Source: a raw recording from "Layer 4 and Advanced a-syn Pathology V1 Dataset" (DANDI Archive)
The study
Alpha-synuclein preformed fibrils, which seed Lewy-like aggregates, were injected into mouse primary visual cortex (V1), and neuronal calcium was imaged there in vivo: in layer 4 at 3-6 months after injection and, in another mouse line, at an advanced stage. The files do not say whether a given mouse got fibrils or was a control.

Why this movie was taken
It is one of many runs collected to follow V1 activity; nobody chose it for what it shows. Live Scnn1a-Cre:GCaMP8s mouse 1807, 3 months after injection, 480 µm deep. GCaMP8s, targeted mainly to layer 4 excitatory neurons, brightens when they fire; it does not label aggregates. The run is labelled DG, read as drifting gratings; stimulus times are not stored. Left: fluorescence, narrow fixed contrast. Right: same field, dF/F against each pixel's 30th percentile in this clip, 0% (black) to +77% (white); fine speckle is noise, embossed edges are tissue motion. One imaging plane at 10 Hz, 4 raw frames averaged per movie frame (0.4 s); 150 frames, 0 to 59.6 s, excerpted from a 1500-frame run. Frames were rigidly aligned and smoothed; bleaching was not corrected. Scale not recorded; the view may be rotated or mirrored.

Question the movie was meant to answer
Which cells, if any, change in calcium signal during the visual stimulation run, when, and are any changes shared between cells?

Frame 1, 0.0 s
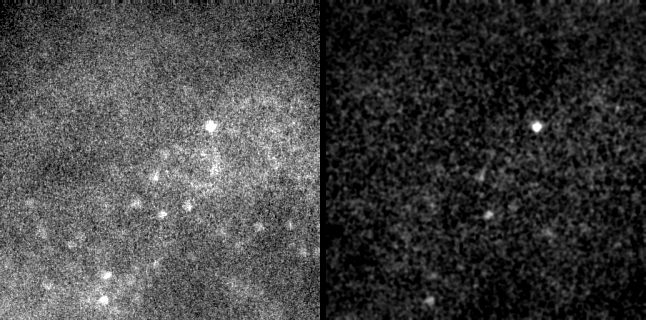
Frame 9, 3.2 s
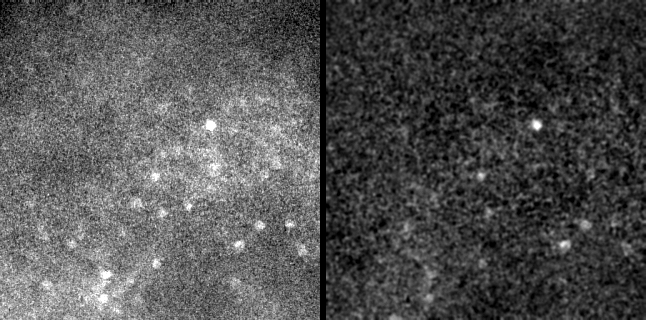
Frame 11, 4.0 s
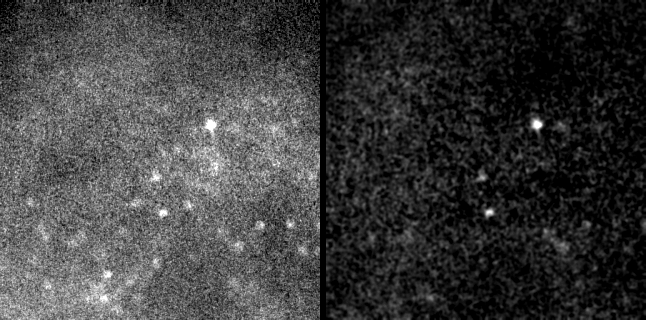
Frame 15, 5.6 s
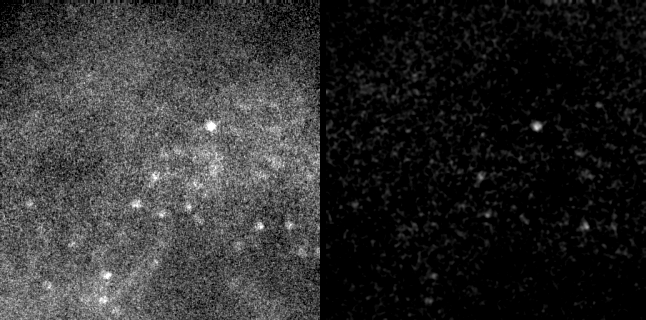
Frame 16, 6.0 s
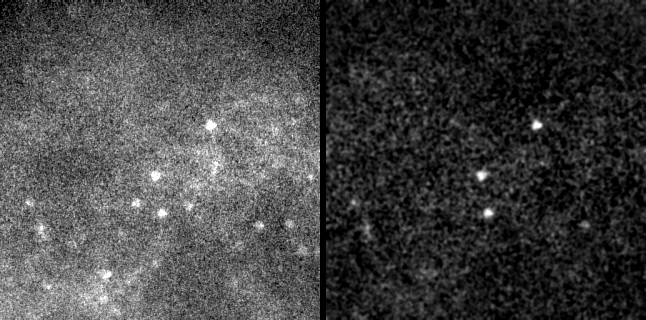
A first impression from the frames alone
One layer 4 neuron stays elevated for about 26 s, then fades over about 2 s. Seen: this cell is the strongest dF/F signal in nearly every frame to about 26 s, often saturating the scale, and is only slightly above the haze at 27.6 s. Known: GCaMP8s decays quickly after brief firing, and other cells here lost most of their signal within about a second, so real elevation this long would need repeated spiking or impaired calcium clearance. Inference: it may be hyperexcitable, receive sustained drive or handle calcium abnormally. Duller readings are that the 30th-percentile baseline comes mostly from after the plane moved, or that a bright resting or autofluorescent object left focus. Partial dips (5.6, 7.6, 16.0 s) suggest some modulation, but several coincide with low haze.

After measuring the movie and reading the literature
Focus shift, not firing, probably dims bright neuron
A neuron that looks switched on for 26 seconds and then fades is most likely a steadily bright cell that slips partly out of view when the imaged slice of brain shifts slightly.

Proof is limited from the start: without a z-stack, structural channel or off-wavelength image, neither axial motion nor a static cell can be shown directly. What follows concerns one cell in one movie.

The first reader saw a neuron in mouse visual cortex that seemed on for about 26 s and then faded, and asked whether it was hyperexcitable or cleared calcium poorly. The object and its dimming are real. A calcium event with that shape is not supported.

The core is clipped in the fluorescence panel and often in the dF/F panel, so I estimated brightness from the unclipped flanks; injected constant objects returned with SD 2.5-4.3. The cell averages 61 units in frames 1-64 and 18 in frames 91-150. It never vanishes. It reaches half at 26.8 s and 10% at 30.4 s.

The image around it changes then too. A scan of every split point in non-cell pixels puts the clip's largest change at frame 64, where the cell breaks; 0 of 5 other movies has one as large. An index of this change steps in 4 of 4 quadrants, and a dim process changes outline for good. Across frame 64, 16 of 65 bright spots dim and 4 brighten by more than 5 SE, the most of any split; 5 of 12 fitted cells fall below half. Lateral motion is under a pixel. A lasting axial shift or deformation is the simplest inference.

Several results do not help it. Most spots (45 of 65) show no such step and 3 of 12 fitted cells rise modestly. The cell and index agree at r 0.97 in level, but only 0.13 frame to frame, so this is mainly a shared slow step. The late mapping over-predicts early brightness, the width shows no blur, and 62% of early variance is unexplained. I put the shift at 0.85 as the main cause.

Processing made the plateau look stronger. The clip-wide 30th percentile falls mainly after the shift: early dF/F is +82% (median) with it, but -19% to +34% with a baseline from frames 1-64. Four-frame averaging cannot create a 26 s plateau but hides fast transients; rigid alignment cannot correct axial shifts; the excerpt hides what came before. The cell has the smallest discrete rises of 12 fitted cells, while C and J show clear transients.

Why it is bright is untested: high resting indicator, ill health, steady firing or autofluorescence. Injection status is unknown.

The record gives no results and no paper was found. Focus-driven intensity change is a known artefact (PMC7318612), and nothing here is left as new.

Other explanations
1. Sustained firing or impaired clearance that ends at 26 s (about 0.08 as main cause of the fall). For: early variation exceeds fit noise; width does not change; difference correlation with the index is low. Against: the fall coincides with the clip's largest non-cell image change and with 15 other spots dimming.

2. Tonically high calcium while in focus, hidden by the shift (about 0.2 as the reason it is bright; compatible with the main explanation). For: residual early CV 13% after index and haze. Against: smallest discrete rise of 12 fitted cells (0.56 vs 1.22 and 2.70 in positive controls C and J). Resting brightness or autofluorescence fits equally.

3. A shared neural state or stimulus change at 26 s (about 0.07). For: stimulus times are unknown; some cells (C) were in a transient just before. Against: non-cell change in 4 of 4 quadrants and altered shape of a process, lasting to the end.

4. Bleaching (<0.02). Against: no steady loss in frames 1-64, then a 5 s drop; 4 of 65 spots brighten.

5. Display ceiling and clip-wide baseline: shown to contribute to the plateau's look.

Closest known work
Nearest: PMC7318612 (opened, passages). Same: z-motion makes regions change intensity as they go in or out of focus, confounding activity. Differs: synaptic boutons, z measured with a reference volume. It also says somata (about 10 um) change relatively little for a few microns, which counts mildly against a small shift here: a 70% loss needs a larger shift or a small bright object. Nothing is left as new.

PMC8643497 (opened, passages): raised layer 2/3 activity in S1 nine months after striatal fibrils, GCaMP6s with mRuby2 for registration. Differs in region, layer, time and in being a population measure; no single persistently bright cell in the passages read.

PMC10060165 (opened, passages): jGCaMP8 kinetics, half-decay about 0.2 s in its fly assay; supports only that a 26 s plateau is not one transient.

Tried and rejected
Core ROI mean: clipped in frames 1-65; replaced by a censored fit checked by injection.
Lateral drift: too small.
Width as a defocus signature: no change, uninformative or mildly against.
Early-from-late prediction: r 0.51, over-predicts; training set includes frames 61-64.
Early-vs-late spot counts (25 dim, 10 brighten of 65): mix in later changes; replaced by the local step scan.
Unmatched block correlations: redone matched.
Not done: raw 10 Hz traces, off-wavelength channel, full 1500-frame run, cell matching across depths.

